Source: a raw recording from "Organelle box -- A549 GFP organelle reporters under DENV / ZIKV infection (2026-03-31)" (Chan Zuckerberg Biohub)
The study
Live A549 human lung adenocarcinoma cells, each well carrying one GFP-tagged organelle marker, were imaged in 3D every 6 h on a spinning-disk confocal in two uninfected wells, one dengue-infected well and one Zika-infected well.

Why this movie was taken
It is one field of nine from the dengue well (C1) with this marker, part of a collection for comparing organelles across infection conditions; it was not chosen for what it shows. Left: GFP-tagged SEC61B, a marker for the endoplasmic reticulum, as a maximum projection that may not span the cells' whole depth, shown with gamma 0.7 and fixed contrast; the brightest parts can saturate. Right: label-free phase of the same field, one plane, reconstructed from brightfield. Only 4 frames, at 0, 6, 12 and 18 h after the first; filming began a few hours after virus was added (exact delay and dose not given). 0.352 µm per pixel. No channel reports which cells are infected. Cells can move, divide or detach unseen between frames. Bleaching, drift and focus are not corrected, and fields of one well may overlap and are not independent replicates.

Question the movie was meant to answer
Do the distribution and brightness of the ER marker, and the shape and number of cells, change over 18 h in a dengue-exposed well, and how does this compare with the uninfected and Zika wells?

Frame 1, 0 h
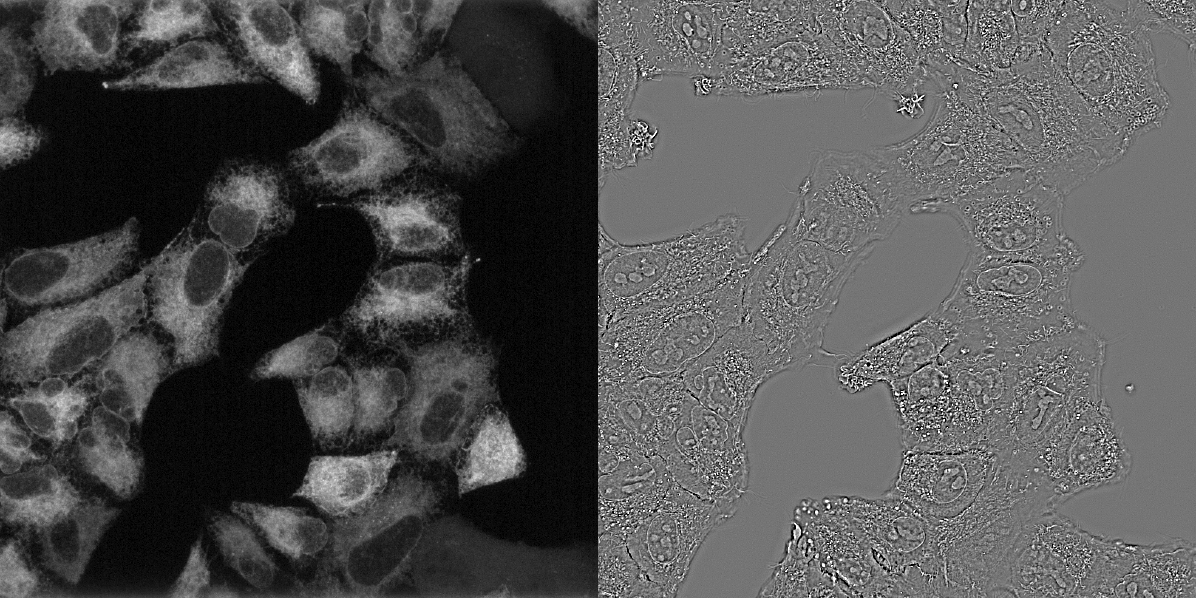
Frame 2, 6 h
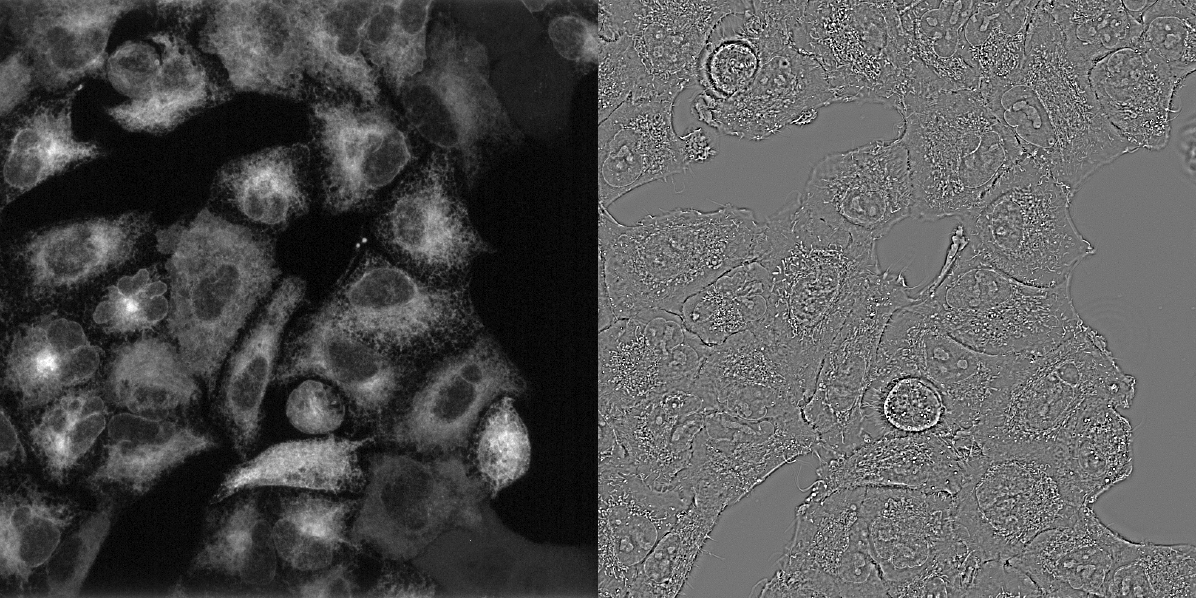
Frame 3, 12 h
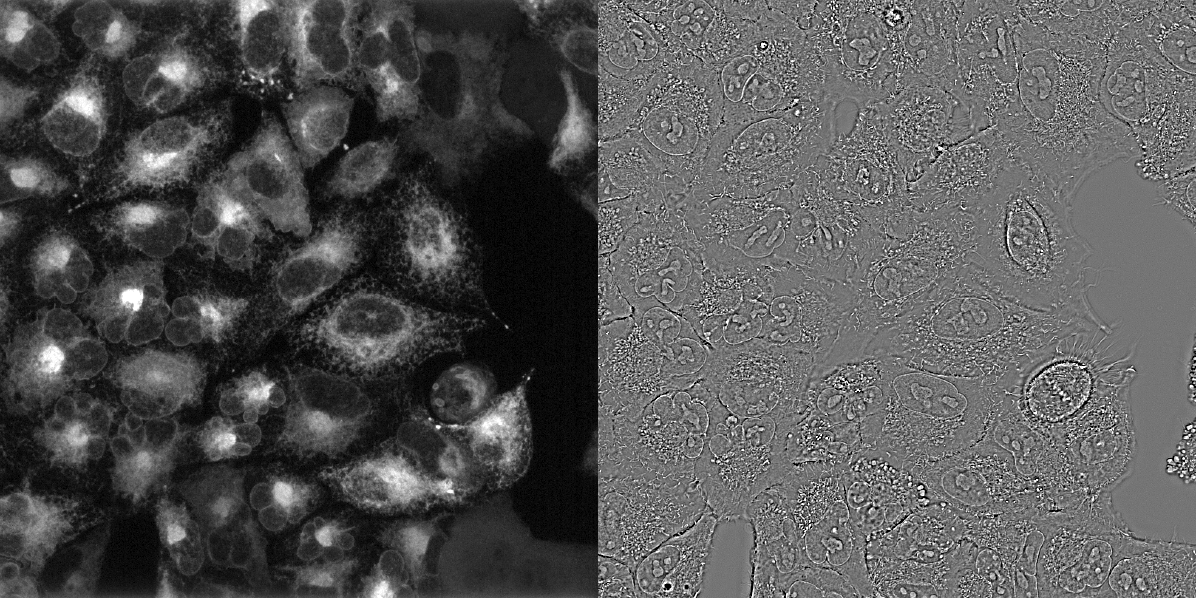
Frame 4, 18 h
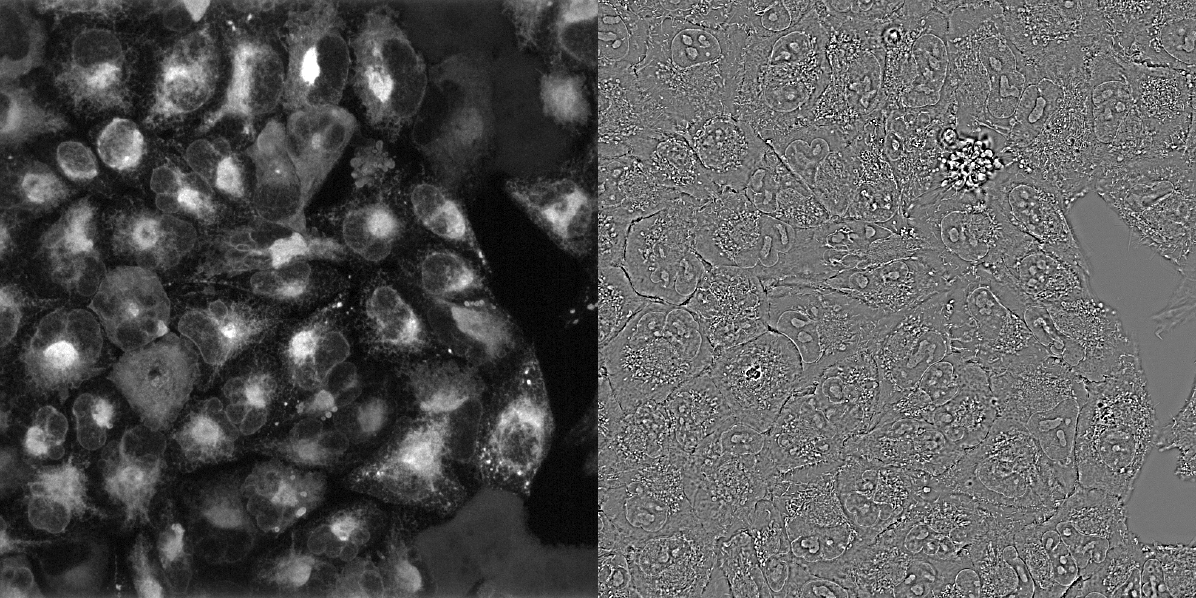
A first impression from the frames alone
Nuclear lobes form rosettes around a central ER focus, even where the focus is small. In the 6 h cell the nuclear lobes sit like petals around a compact SEC61B focus. At 18 h an evenly labelled cell seems to have lobes around only a small, weak central spot, with no large mass. If so, a bulky ER mass pressing outward is not needed to shape the nucleus. A shared centre, probably the centrosome with its microtubules and dynein, could draw in both the nuclear envelope and the ER. The masses could equally settle into older lobes left by failed mitosis, since lobed nuclei exist at 0 h and in uninfected cells. Which comes first, lobes or mass, is unresolved and would separate a pulling mechanism from a pushing one.

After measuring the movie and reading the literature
Lobed nuclei ring a central ER bright spot
In a dengue-exposed well some many-lobed nuclei sit like petals around a bright ER spot, but lobed nuclei also face the ER centre before the spot appears and in a few uninfected cells, so the picture is probably ordinary cell layout plus a known virus-related ER clump and does not show what shapes the nucleus.

What could not be tested comes first: no cell can be followed from before lobing to after the mass forms, and there is no centrosome, DNA or infection marker and no z-stack. Pulling, pushing and pre-existing lobes therefore cannot be separated.

The pattern is there. At 6 h one cell has five rimmed nuclear lobes in an arc around a compact SEC61B focus about 5.5 µm wide. At 12 h several neighbours look alike. At 18 h two evenly labelled cells show dark patches around spots 4.2-4.5 µm wide. 'Rosette' is generous: the arrangements are open arcs. A maximum projection could place lobes and focus in one plane falsely, especially in the blurred smooth cells.

The key inference does not hold. The smooth cell was used to argue that a bulky mass is not needed. At 12 h the cell in the same place is multilobed and holds a saturated mass of 49 µm2, while a neighbour moves little. If it is the same cell, which is unproven, the small spot followed a large mass.

Lobes are more evenly spaced around the brightest ER than around matched points in 14 of 14 dengue cells, but also in 3 of 3 cells at 0 h and 4 of 4 uninfected cells from one field. Individually only 3, 0 and 1 of these are significant, and angular span barely differs from the null. So the sense of orientation is not shown to be specific to infection. Against this reading, arcs are wider in dengue than uninfected cells (153° vs 99°, p=0.025), weakening to p=0.076 when lobe number is restricted.

Lobe number falls with mass area at 12 h (rho -0.47, n=23) and is not significantly related at 18 h (n=22). Against a simple dismissal of pushing, it rises with focus contrast at 12 h (rho +0.56), though not at 18 h. Scoring was unblinded.

Compact foci recur in 3 of 3 other infected movies and are absent from interphase cells in 2 of 2 uninfected movies. The simplest account is lobed nuclei lying around the cell centre, plus a compact ER body added there in infected wells. That body is published: the nearest paper opened, PMC8699624, shows Zika viroplasms with the centrosome at the core and a bean-shaped nucleus, and similar bodies in dengue. PMC10754076 finds ER cluster movement independent of microtubules, which weakens shared dynein pulling. Lobes around a centrosome are described in HL-60 cells (PMC516025). Only the combination, a multilobed arc around such a body, is left as new.

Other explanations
A. Centrosome/dynein pulls envelope and ER to a shared centre, enhanced by infection (about 15%). For: shared centre; wider arcs in dengue; nocodazole-sensitive lobing around the centrosome in HL-60 cells. Against: same evenness in controls (4/4) and at 0 h (3/3); published ZIKV compartment movement unaffected by nocodazole; viroplasms assemble without microtubules or centrosomes. As a background cause of lobing it is compatible with the best explanation.
B. A growing mass pushes out multiple lobes (about 15%). For: bean-shaped nuclei beside viroplasms in print; crescents here; the contrast correlation at 12 h. Against: lobes without masses; lobe number flat or falling with area. The small-focus smooth cell does not refute it, because its position held a large mass 6 h earlier.
C. The smooth cell's spot is a remnant of a dispersed mass, perhaps in a failing cell (about 55% for that one cell). For: loss of ER network and its apparent predecessor. Against: identity uncertain; phase shows no clear death.
D. Projection overlap: lobes and focus at different depths. Not excludable for any cell without z-stacks; most serious for the two smooth cells, less so for sharply rimmed, side-by-side petals.
E. Frame or camera artefact (<3%): frame correlations 0.26-0.42, so no repeats; estimated shift at most 7 px; saturation inflates bright masses but not the smooth-cell spots.

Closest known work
NEAREST, PMC8699624 (passages read): ZIKV gathers the ER into a toroidal or spherical viroplasm with the centrosome at its core and a concave 'bean-like' nucleus beside it; DENV-2 forms similar ones more slowly. Same: compact ER body and deformed nucleus. Differs: SNB19 cells; no multilobed arcs in the passages read.
PMC10754076 (passages read): ZIKV ER clusters merge into perinuclear compartments of 50-300 µm2, independent of microtubules and actin. Differs: no nuclear lobing in the passages read.
PMC9640912 (passages read): perinuclear ER signal rises over 20 h of DENV infection. Differs: no nuclear shape result in the passages read.
PMC516025 (passages read): HL-60 centrosome often surrounded by nuclear lobes; nocodazole prevents lobing; dynein-pulling model. Same geometry and proposed mechanism. Differs: granulocytes, no virus.
PMC8019731 (passages read): microtubules and dynein needed for neutrophil nuclear hypersegmentation in H. pylori infection. Differs: bacterium, neutrophils.
PMC3447744 (abstract only, not opened): cytomegalovirus kidney-shaped nucleus around an assembly body.
LEFT AS NEW: only the multilobed arc around a flavivirus-type ER body in A549 cells, a variant of both known pictures.

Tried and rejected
First geometry test: loose null, 2-lobed uninfected cells and a border focus; replaced by the matched test in a check, which leaves per-cell evidence weak. Jittering lobe marks by 3 px kept the evenness result in 90-100% of trials. Whole-field focus counts also count ER texture, debris and a mitotic cell (74-77 saturated pixels in uninfected2_1 at 0 and 6 h), so they are not used as evidence. Tracking the smooth cell: only positional continuity. Tracking 0 to 6 h: cells moved too much. Share of lobed nuclei per well: not claimed, because scoring was unblinded and cells were chosen for visible lobes. A last search on dengue and lobed nuclei was refused; an earlier one on that subject found nothing closer.

